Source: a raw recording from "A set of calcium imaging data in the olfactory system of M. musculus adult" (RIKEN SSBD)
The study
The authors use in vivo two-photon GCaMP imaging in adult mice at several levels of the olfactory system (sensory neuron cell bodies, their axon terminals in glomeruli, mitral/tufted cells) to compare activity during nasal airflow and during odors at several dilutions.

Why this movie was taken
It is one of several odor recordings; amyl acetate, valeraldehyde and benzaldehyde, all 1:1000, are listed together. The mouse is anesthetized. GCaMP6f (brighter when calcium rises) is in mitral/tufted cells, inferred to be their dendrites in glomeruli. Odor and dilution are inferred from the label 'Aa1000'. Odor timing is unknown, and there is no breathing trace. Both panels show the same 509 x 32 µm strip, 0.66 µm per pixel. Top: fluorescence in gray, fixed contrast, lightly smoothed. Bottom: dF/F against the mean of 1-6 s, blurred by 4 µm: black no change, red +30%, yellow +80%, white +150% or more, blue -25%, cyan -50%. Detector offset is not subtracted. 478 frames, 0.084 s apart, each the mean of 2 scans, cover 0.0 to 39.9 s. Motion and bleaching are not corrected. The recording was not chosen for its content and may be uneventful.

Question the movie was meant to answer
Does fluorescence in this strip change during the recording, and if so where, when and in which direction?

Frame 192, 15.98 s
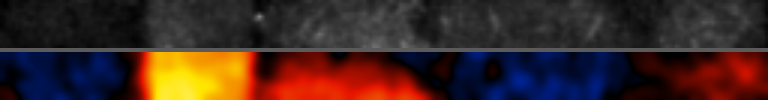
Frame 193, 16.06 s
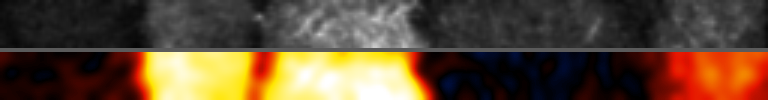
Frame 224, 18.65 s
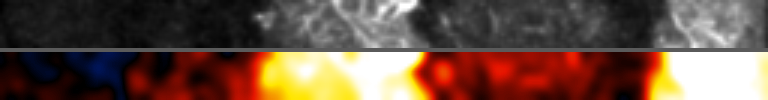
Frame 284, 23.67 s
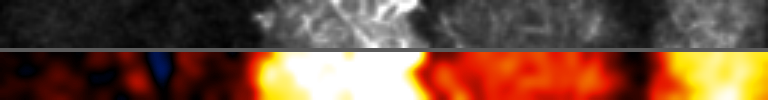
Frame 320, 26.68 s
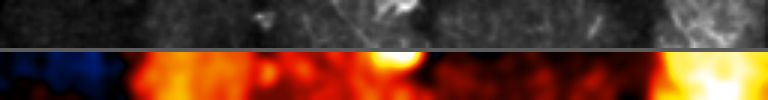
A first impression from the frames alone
First glomerulus recruited fades during odor, rebounds at the inferred offset, and stays active to the end. Seen: these tufts jump first at 15.98 s, fade to near baseline by about 18.7 s, climb again from about 26.6 s as the glomerulus beside the spot collapses, and still pulse at 39.9 s. Known: GCaMP6f decay cannot sustain or rebuild a signal for more than 13 s, and offset and after-responses have been reported in the bulb. Inference: sensitive axons may adapt or enter depolarisation block and recover as odor thins; release from inhibition or a circuit after-effect are alternatives. Having onset, suppression, rebound and persistence in one glomerulus helps separate these models.

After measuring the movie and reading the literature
Early-responding glomerulus fades during odor, rebounds afterward
In one recording from an anesthetized mouse labelled as smelling amyl acetate, the first glomerulus to respond goes nearly silent within about three seconds, switches back on just after the odor apparently ends, and keeps pulsing about three times a second until the recording stops 13 seconds later.

The cause cannot be tested on these files: there is one amyl acetate trial, no dilution series, no axon terminals, no odor or breathing trace. What follows separates what is seen from what is inferred.

Seen. A glomerulus is where sensory axons carrying one odor receptor meet the dendrites of the bulb's output cells. In this strip 1 of 5 glomeruli fades and then rebounds; over three movies it is 1 of 15 glomerulus-odor pairs. It brightens in frame 192 (15.98 s), at most about one frame before its neighbour. It fades with a time constant near 1.5 s to 5-11% of its onset level while that neighbour stays bright, rises again from frame 319 (26.6 s), and holds 75% and then 65% of the onset level, pulsing at 2.9 Hz to the end. A dip below baseline before the rebound is marginal.

Averaging two scans per frame, smoothing and fixed contrast cannot produce a ten-second silence and return in one glomerulus. Texture, position, borders, saturation and repeated frames were checked. The dF/F size does depend on the display offset.

The companion movies date the odor: strong responses begin near 16 s in all three, and the spot glomerulus falls at 26.4 s in each, so an odor of about 10 s is inferred. They also show odor dependence. Valeraldehyde drives the same glomerulus throughout and leaves an undershoot. Benzaldehyde drives it weakly without fading, and it and the dim end glomerulus stay active after odor. So after-odor activity is not unique to amyl acetate, but fade and rebound is.

Inferred. The best account is over-driven sensory neurons that stop passing spikes and recover as odor thins. A published study found rapid complete adaptation and rebound in the most sensitive glomerulus, with the adaptation already present in receptor terminals and resistant to blocking presynaptic feedback (PMC11633753). Two things fit less well: there that glomerulus lags at strong concentration, here it leads; and valeraldehyde gives a large response here without any fade of this kind. Release from the neighbour's inhibition is less likely, because with benzaldehyde that neighbour is brighter and this glomerulus still rises, but unimaged glomeruli could inhibit it.

The tail could be lingering odor or circuit activity. Timing within the cycle does not settle it: the shift appears against two reference glomeruli and not the third.

What is left as new is an amyl acetate example with a rhythmic tail of at least 13 s. The source paper was not found.

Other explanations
1. Release from lateral inhibition by the adjacent spot glomerulus (about 15%). For: rebound begins as it falls. Against: in benzaldehyde the spot glomerulus is brighter (129 against 107 gray) yet the leader rises; in valeraldehyde both are active. Limits: the leader is dim in benzaldehyde, and inhibition may depend on other, unimaged glomeruli. Release alone does not supply drive for 13 s.
2. Post-inhibitory rebound or circuit after-discharge in the bulb (about 15%). For: off-type responses exist (2% of 91 glomerular regions, PMC3578271); two glomeruli in the benzaldehyde movie also stay active after odor. Against: valeraldehyde is followed by undershoot; feedforward and presynaptic feedback inhibition were tested and rejected as the cause of the fade in the analogous published case.
3. Ordinary transduction adaptation (about 3%): explains the fade, not recovery as odor falls.
4. A second odor pulse near 26.6 s (about 2%): spot, G4 and right glomeruli all decline then. Weak lingering odor is not excluded and is part of the preferred account.
5. Motion, focus, bleaching, splice, display (under 1%): checks.

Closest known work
PMC11633753 (opened; Sci Adv 2024), nearest. Same: mouse mitral/tufted dendrites in glomeruli, GCaMP6f, urethane in the imaging methods; the most sensitive glomerulus switches at high concentration from sustained to rapid, complete adaptation, falls below baseline and rebounds (Fig 2H, K; 1.35 dF/F, N = 9). Rapid adaptation also in receptor terminals and resistant to GABA-B/D2 block (Fig 3); modelled as Na-channel inactivation. A glomerulus responding to hexyl acetate, another ester, adapts rapidly too. Differs: mainly ethyl tiglate; the primary glomerulus lags others at strong concentration; delayed rebound 'long after the stimulus ends' for 60 s odor, here within about a second; rhythm-locking of the rebound is not described in the passages read. Left as new: an amyl acetate case, sampled at 12 Hz, with a rhythmic tail of at least 13 s.
PMC3578271 (opened). OFF responses in juxtaglomerular cells (isoamyl acetate example) and 2% of 91 glomerular regions; some ON cells become inhibited at high concentration. Differs: calcium dye, mixed cells, transient OFF.
PMC11908152 (opened). High-affinity M/T glomeruli often non-monotonic with concentration (isoamyl acetate and benzaldehyde among the odors), explained by inhibition and described as not rapid adaptation; no text match for offset or rebound.
PMC4585128 (opened; no match for rebound or offset terms). Abstract: habituation after 30 s odor.

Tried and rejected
- Phase advance as evidence for residual odor: dropped. Seen against 2 of 3 reference glomeruli, absent against the third, with pre-odor drift.
- Clear suppression below baseline before the rebound: downgraded to marginal, 5.0 against 5.4.
- Bleed-through from the bright neighbour: gap columns 130 and 250 carry much less post-odor modulation than the leader. In the faded period gap column 250 is similar to the leader (2.65 against 1.8-3.4), so scatter may contribute and the faded rhythm is not interpreted.
- Phase inversion while faded: not seen; leader minus G4 stays 84-113 degrees through onset, fade and early rebound, subject to that scatter.
- Two glomeruli mistaken for one: ratio and texture constant.
- Saturation, repeated frames, black-level clipping: not found in the leader.

